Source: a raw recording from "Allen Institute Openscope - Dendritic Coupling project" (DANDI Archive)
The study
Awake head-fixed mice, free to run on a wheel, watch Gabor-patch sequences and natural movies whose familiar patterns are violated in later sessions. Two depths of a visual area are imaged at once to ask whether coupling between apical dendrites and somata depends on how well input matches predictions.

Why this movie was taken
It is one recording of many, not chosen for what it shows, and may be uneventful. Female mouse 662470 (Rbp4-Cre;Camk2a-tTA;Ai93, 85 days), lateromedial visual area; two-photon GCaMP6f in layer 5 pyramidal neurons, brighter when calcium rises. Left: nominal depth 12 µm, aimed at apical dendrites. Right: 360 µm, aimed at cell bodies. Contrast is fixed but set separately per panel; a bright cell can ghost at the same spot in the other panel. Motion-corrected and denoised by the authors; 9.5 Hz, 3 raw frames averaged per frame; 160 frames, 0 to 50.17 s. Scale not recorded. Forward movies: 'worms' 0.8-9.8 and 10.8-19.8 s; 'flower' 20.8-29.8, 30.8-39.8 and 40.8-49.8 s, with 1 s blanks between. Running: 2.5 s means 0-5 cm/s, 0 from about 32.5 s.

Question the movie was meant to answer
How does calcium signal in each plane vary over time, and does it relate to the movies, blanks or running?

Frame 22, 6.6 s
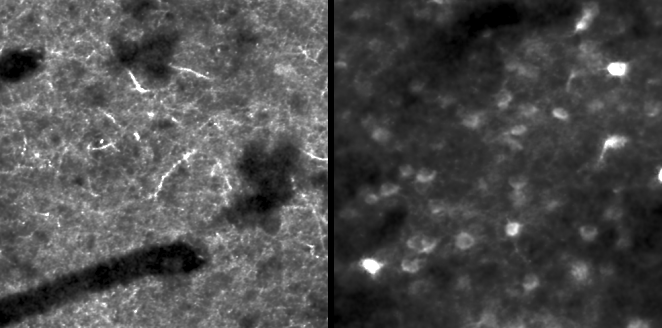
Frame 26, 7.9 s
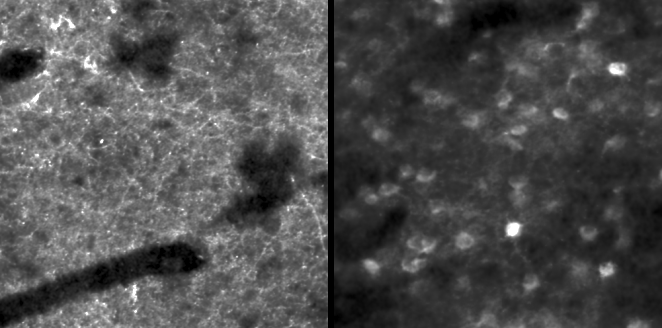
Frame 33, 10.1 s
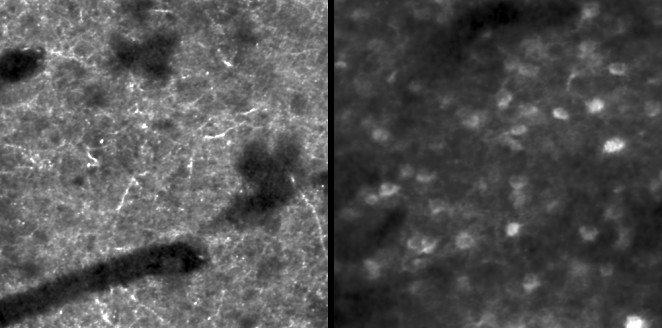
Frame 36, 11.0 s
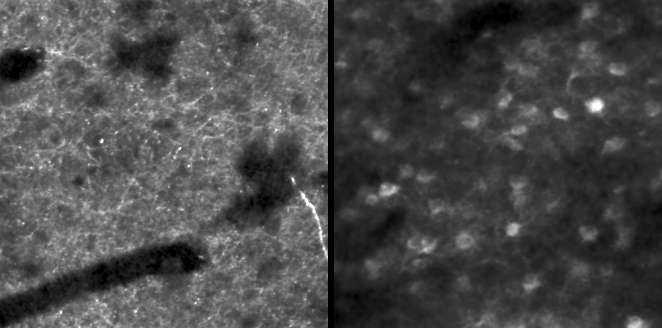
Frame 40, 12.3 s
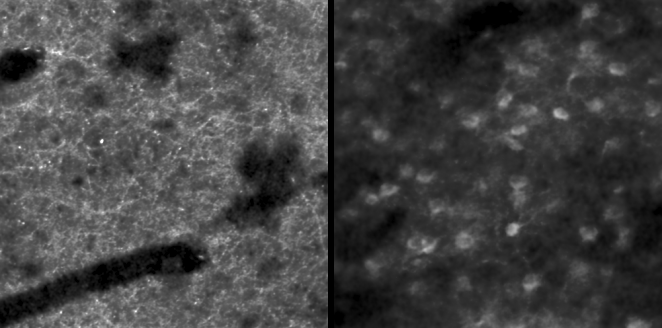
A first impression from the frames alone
Proposed tufts all lie to the left of their somata, suggesting a tilted apical axis that may explain some 'uncoupled' bursts. Seen: in all five proposed pairs the recurring branches lie left of the co-active soma, and often lower. The upper right soma pairs with branches nearer the middle. The lower-right-edge soma pairs with segments at and below the long vessel. The blurred lower-right soma pairs with a short branch below that vessel. The upper soma of 26.8 and 39.1 s pairs with upper-left branches. The cut-off top-edge soma pairs with the left-hand puncta. Two strong somatic bursts with little tuft signal (5.7 and 30.9 s) are in cells near the left side, whose tufts would then fall outside the field. The branch beside the right-hand vessel, which has no soma in view, would belong to a cell beyond the right edge. Inference: trunks may lean relative to the optical axis, or the planes may be offset laterally, so some apparent uncoupling is geometric. Caveat: most paired somata sit at the right or top, so field cropping alone favours leftward partners.

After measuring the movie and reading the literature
Tufts sit sideways from some cell bodies
In one mouse, surface dendrites that light up with a deep cell body tend on average to lie a similar sideways distance from it in three recordings over ten days, shown clearly for only a few individual cells, and the cause and its effect on apparently unlinked activity are untested.

Tracing trunks through a z-stack, the test that would settle this, cannot be done here. Nor did I repeat the population analysis without its best cells. The claim is therefore confined to one mouse and to an average.

A layer 5 pyramidal cell reaches the surface through an apical trunk and spreads a tuft there. Imaging both planes can show coupling only if soma and tuft are both in the picture. The first reader saw co-active branches to the left of their somata and suggested a lean.

The reader's five pairs do not establish it. Cropping alone would put all five left about 8% of the time, and one of the five, the upper-right soma, is both clear and on the common vector. A test that keeps the cropping does show a bias: around 69 somata, tuft-plane correlation peaks about 120 px left and slightly below, beyond shuffles of soma identity (p=0.004) and of time (p<1/61). The leftward asymmetry recurs in 2 of 2 further sessions of this mouse, although one peak is not significant and one session's largest raw peak is on the right. It is missing from 2 of 2 well-sampled movies of other mice; a fourth mouse with 7 ROIs leans left.

Of 12 somata tested singly, 6 exceed the null and 3 of these lie near the vector. Soma (256,104) lights the same branches, about 115 px left and 37-48 px below, in three sessions (r 0.75 and 0.46 against a median of zero). Soma (286,66) repeats in two. Six other somata active in both main and third session did not pass 3 SD. Crosstalk sits at zero offset and was masked; single-plane images averaged over 0.3 s do not shift pixels.

The cause is inferred. Tilt between optical and apical axes is my preferred reading (0.6 if the displacement is real); a lateral offset of the scan planes would look identical, and my trunk-direction measure failed its control.

That geometry explains bursts without tuft signal is untested in substance. The vector, if universal, puts 32 of 69 tuft centres outside the field, but left cells show no difference by one measure and a weak one by another (p=0.08). The 30.9 s burst has branches at the left edge, with other cells active. Soma-only events are ordinary: 39% in traced V1 cells (PMC6974354), the nearest paper opened. What remains new is the displacement estimate itself, useful mainly to analysts of this dataset.

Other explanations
1. Field cropping alone. For: all five pairs left has p 0.08 by cropping. Against: the permutation null contains cropping and is exceeded for asymmetry in 3 of 3 sessions. 0.08.

2. Lateral offset between scan planes with upright trunks. For: gives the same rigid vector; L and R shift differently between sessions by ~20 px. Against: nothing decisive. Low-frequency (vessel-like) plane-to-plane correlation peaks at (-144,+72) and (-136,+64) in two sessions but at (+120,+160), edge of search, in the main one, and vignetting confounds it; it would fit tilt or offset alike. About 0.3.

3. A few coordinated cells or population events dominating the average. For: several events are population-wide (f22, f62, f91); only 3 of 12 tested somata individually fit; leave-out not run. Against: cells 256,104 and 286,66 repeat over days, and the time-shift null keeps co-activity. 0.12.

4. Crosstalk: ghosts sit at zero offset (Z ~10) and were masked; it cannot make a 120 px offset.

5. Data handling. Each panel is a single plane, not a projection, so no z-collapse made the offset. Averaging 3 frames (~0.3 s) can merge near-simultaneous cells and blur pairing, but does not move pixels; denoising likewise (inference). Zero-offset ghosts show both panels share one pixel frame. 'Left' is picture-left only, since the movie may be mirrored or rotated. The 50 s excerpt limits events per cell and could over-represent a few cells.

FOR THE BURSTS: ordinary soma-only events. PMC6974354 reports 39% of somatic events not detected in tuft. Left-side tests: partner strength against soma x rho 0.06, p 0.54; event-linked branch area left 151, right 300 px, p 0.08, rho 0.20, p 0.018, 147 non-independent events; predicted in-field/out-of-field medians 1378/541, 62/0, 142/154. Vessel shadow is another option for (180,226), whose predicted tuft falls on the long vessel (inference).

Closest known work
NEAREST: PMC6974354 (opened, passages): semi-simultaneous soma/trunk/tuft imaging of V1 layer 5. Same: soma-tuft coupling, whole-tuft events; 39% of somatic events not detected in tuft. Differs: each neuron was followed along its trunk and reconstructed from z-stacks, so field geometry does not arise; no population displacement in the passages read. Left as new: a displacement estimated from co-activity alone, in one mouse.
PMC10860604 (opened, passages): same lines, not same neurons; no displacement.
PMC10192216 (opened, passages): 400 µm, 512 px fields; no displacement.
PMC13537764 (opened, passages): L5 tufts and somata in alternate sessions; no soma-tuft displacement in passages.
PMC7001879 (opened, passages): L1 dendrites and somata in barrel cortex; nothing on tilt.
PMC7334021 (not opened): L5 apical length differs between primary and secondary visual cortex.
That an oblique imaging axis displaces upper from lower planes is plain geometry (inference); no paper found measuring it this way.

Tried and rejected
First displacement map without row-noise removal: other2 was dominated by horizontal line noise; fixed in a check. In other3, a check hinted at (-116,+28), Z 4.8; after merging duplicate ROIs and cleaning, its leading peak was (+192,-132), so other mice may have vectors of their own. Shaft-direction measure failed its positive control. Texture axis (-16 degrees) is close to the offset axis (about -21) but the tuft plane has the same axis, so it does not discriminate. Brightest-blob partner per soma was scattered. Cross-session identity was clear for cells A and B only. Cell C and D consensus maps did not reproduce between events (pairwise r 0-0.2). Vessel cross-correlation disagreed in the main movie. Movie other5 had 7 ROIs. Not run, calls exhausted: leaving out the two best cells or the population events; bootstrap of the vector.

